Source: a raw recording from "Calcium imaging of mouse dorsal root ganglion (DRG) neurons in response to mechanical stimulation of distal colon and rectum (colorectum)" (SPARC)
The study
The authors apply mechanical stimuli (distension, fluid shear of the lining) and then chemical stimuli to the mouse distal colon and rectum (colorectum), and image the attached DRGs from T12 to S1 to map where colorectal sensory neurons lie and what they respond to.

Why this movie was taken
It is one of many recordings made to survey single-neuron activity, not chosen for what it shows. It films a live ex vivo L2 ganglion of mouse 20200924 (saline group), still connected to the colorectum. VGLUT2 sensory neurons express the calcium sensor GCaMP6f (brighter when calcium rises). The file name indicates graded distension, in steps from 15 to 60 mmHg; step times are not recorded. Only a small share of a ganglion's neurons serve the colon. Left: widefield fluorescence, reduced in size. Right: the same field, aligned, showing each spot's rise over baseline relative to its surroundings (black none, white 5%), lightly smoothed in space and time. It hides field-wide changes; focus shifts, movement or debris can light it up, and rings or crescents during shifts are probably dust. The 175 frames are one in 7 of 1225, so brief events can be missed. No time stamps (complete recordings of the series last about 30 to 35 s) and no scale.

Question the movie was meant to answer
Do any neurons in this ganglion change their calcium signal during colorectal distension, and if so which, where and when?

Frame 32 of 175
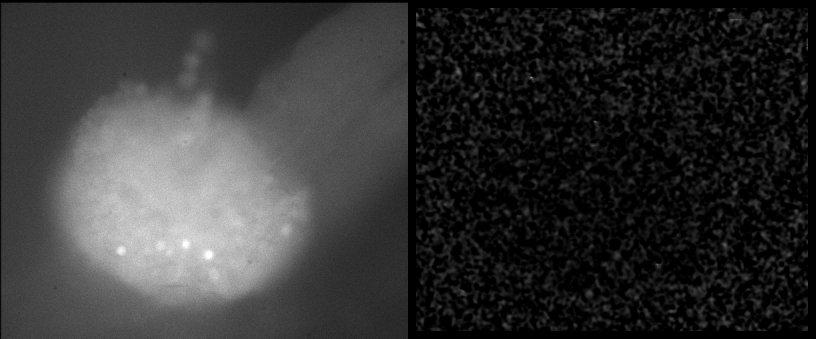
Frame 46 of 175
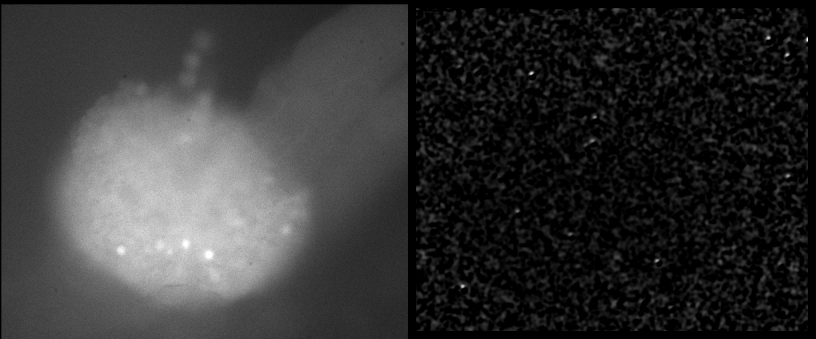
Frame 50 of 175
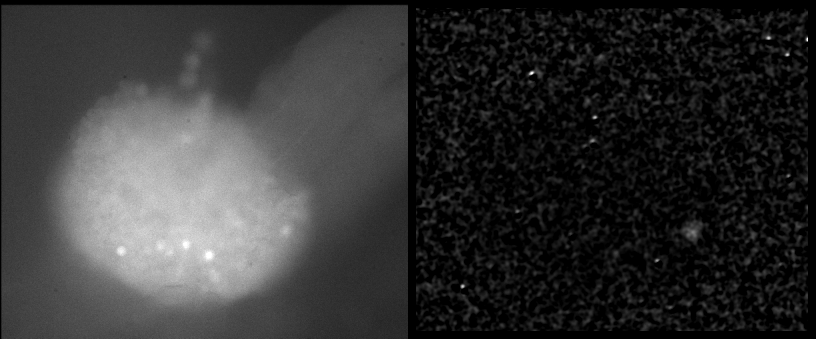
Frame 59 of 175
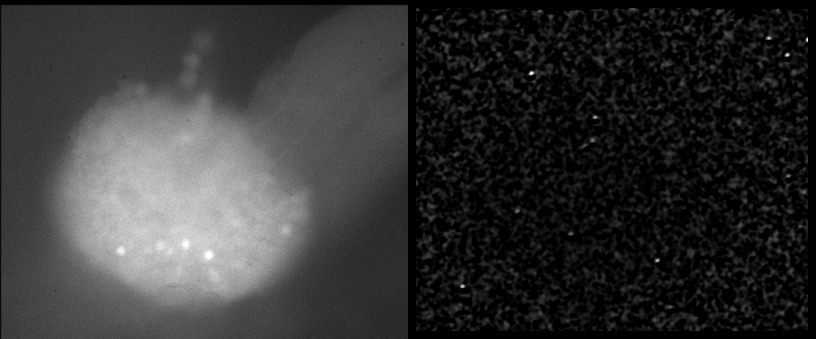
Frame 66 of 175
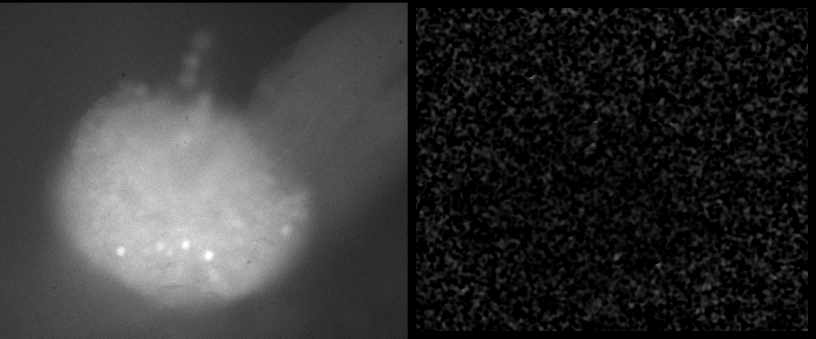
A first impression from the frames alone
One neuron changes from rare small events to frequent large ones, and its largest event comes with no tissue pull. Seen: brief rises of about 1.4-2.5% at 22-24, 36-37, 39-42 and 89-91; about 5% at 101; repeated 3-4% peaks through the fourth displacement; then about 10% at 165, roughly 34 frames after the last displacement began to ease. Established: visceral afferents can be sensitised by strong stretch, and injured sensory neurons can fire spontaneously. Inference: the neuron's excitability drifts upward. Strong distension may sensitise its ending, or the preparation may be becoming spontaneously active whatever the stimulus. A graded pressure code does not explain the order.

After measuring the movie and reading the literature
Sensory neuron bursts after the gut stretch ends
In one mouse sensory ganglion, one nerve cell gave 4 of its 16 calcium flickers in the first 96 frames and 12 in the last 79, the biggest several seconds after the last gut stretch ended, but one run cannot show that the change is more than chance or that stretching caused it.

What cannot be said comes first. There is no unstimulated recording, pressure record or repeat at the same focus, and once the choice of split is allowed for, the rise from early to late is not clearly beyond chance (p=0.086). Cause is untested.

What is seen is real. One dim neuron at the lower margin of this L2 ganglion gives 16 calcium peaks: 4 of about 2-3% before frame 97, then 12, including 5.3% at 101, five of 3-4% in the fourth pull, and a cluster from 150 that reaches 9.6% at 165. I measured these on the deposited images, not the smoothed panel. The source stays in place to about a pixel and other cells do not follow it. With one frame kept in seven, an early event of 10% could not have been missed, but one like that at 101 could.

The shifts used to align the images reveal four growing pulls, at about frames 10-32, 41-64, 74-97 and 106-130. The source paper describes 5-s steps at 15, 30, 45 and 60 mmHg, so I infer that these are those steps and that the largest event came about 7 s after the last release.

Simple drive by stretch does not fit: the trace does not correlate with stretch, step size or edges. The rise at 97 precedes the release by a sampled frame, and peaks in step 4 end before its release. Against my reading, five peaks do fall in the strongest step, one at its onset.

In a second recording with the same pulls at another focus, Lyr2, the place is silent. A simulated copy of the largest event would have been seen at modest blur, but not at strong blur, and small events could be hidden. I infer, from step times and dust, that it is a separate run.

Activity after the last release is not unique: a second site in this movie has one event at 141, and in 4 distension movies 2 of 36 bright sites, some of them dust, peak after it, this neuron and one in L1 of mouse 20200907.

I judge irregular bursting most likely (about 55%), then a stretch response with after-discharge (20%) and sensitisation (10%). Spontaneous transients in DRG neurons are known (PMC11017743). The source passages read do not mention this pattern.

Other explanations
1. Stretch-related response: high-threshold firing to step 4 plus delayed after-discharge (about 20%). For: 5 of 16 peaks in step 4, one at its onset. Against: peaks stop before the release, the rise at 97 precedes the drop, biggest event about 35 frames (roughly 7 s at 5-s steps) after release with a silent gap, nothing in Lyr2.
2. Sensitisation of the ending by strong stretch (about 10%). For: rise after step 3. Against: one run, threshold not probed; Lyr2 silent, run order unknown.
3. Gut contraction or slow wall movement after release (about 8%). Not measured; ganglion displacement is only a proxy for wall tension. The second site active at 141 is compatible with this or with rival 1.
4. Two overlapping neurons (about 10%, compatible with any above). Lower/upper amplitude is about 0.4 at 101, about 1 in step 4 and 0.74 at 164-166, but centres move only about 1 px.
5. Movement, focus or dust artefact (under 3%). The dust at x=249, y=262 is a separate spot with a different trace.

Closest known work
Nearest: PMC11017743 (opened, passages): spontaneous calcium transients in L4 DRG neurons in vivo, in inflammation, silenced by lidocaine; also says receptive-field searching can sensitise nociceptors and raise the share of spontaneously active fibres. Same kind of activity; differs in organ, preparation, inflammation and blocking control. What is left as new: one L2 neuron in a colon-attached ganglion, with its timing relative to the pulls.
PMC7991386 (opened, passages): same group, indicator and protocol; classifies by stimulus response; activity outside the stimulus not described in the passages read.
PMC6513768 (opened, passages): same method in L5-S1, 791 neurons in classes; L2 not covered.
PMC3791392 (opened, passages): ongoing calcium transients in rectal spinal afferent endings during maintained stretch; endings, not somata.
PMC6288476 (opened, passages): review of colorectal afferents and sensitisation after inflammation or mediators; the passages read do not cover change within one run.

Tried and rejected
Not supported: locking to stretched state, level or step edges; an off-response at 97, since the rise precedes the drop by a sampled frame; movement, dust, saturation or repeated frames as the source. Left open: two overlapping cells; missed early events of up to about 6%. A late-versus-early split chosen after seeing the data (r=0.48, no tested shift larger) was replaced by a corrected test, p=0.086.
Could the image processing have made it? The right panel is smoothed in time and space, so sizes were taken from the left panel, which is reduced in size and appears already aligned; this can blur two cells together but does not create a 27-SD event. Keeping one frame in 7 can miss or shrink brief events and so affects the count and the early/late contrast.
Simultaneous capture of Lyr1 and Lyr2 judged unlikely; jitter correlations were mixed. My L6 peak scan failed because of large displacement; one repeatedly active L6 site at (285,86) was not verified. Three searches for after-discharge following distension gave no direct match; they cover titles and abstracts of open papers only.

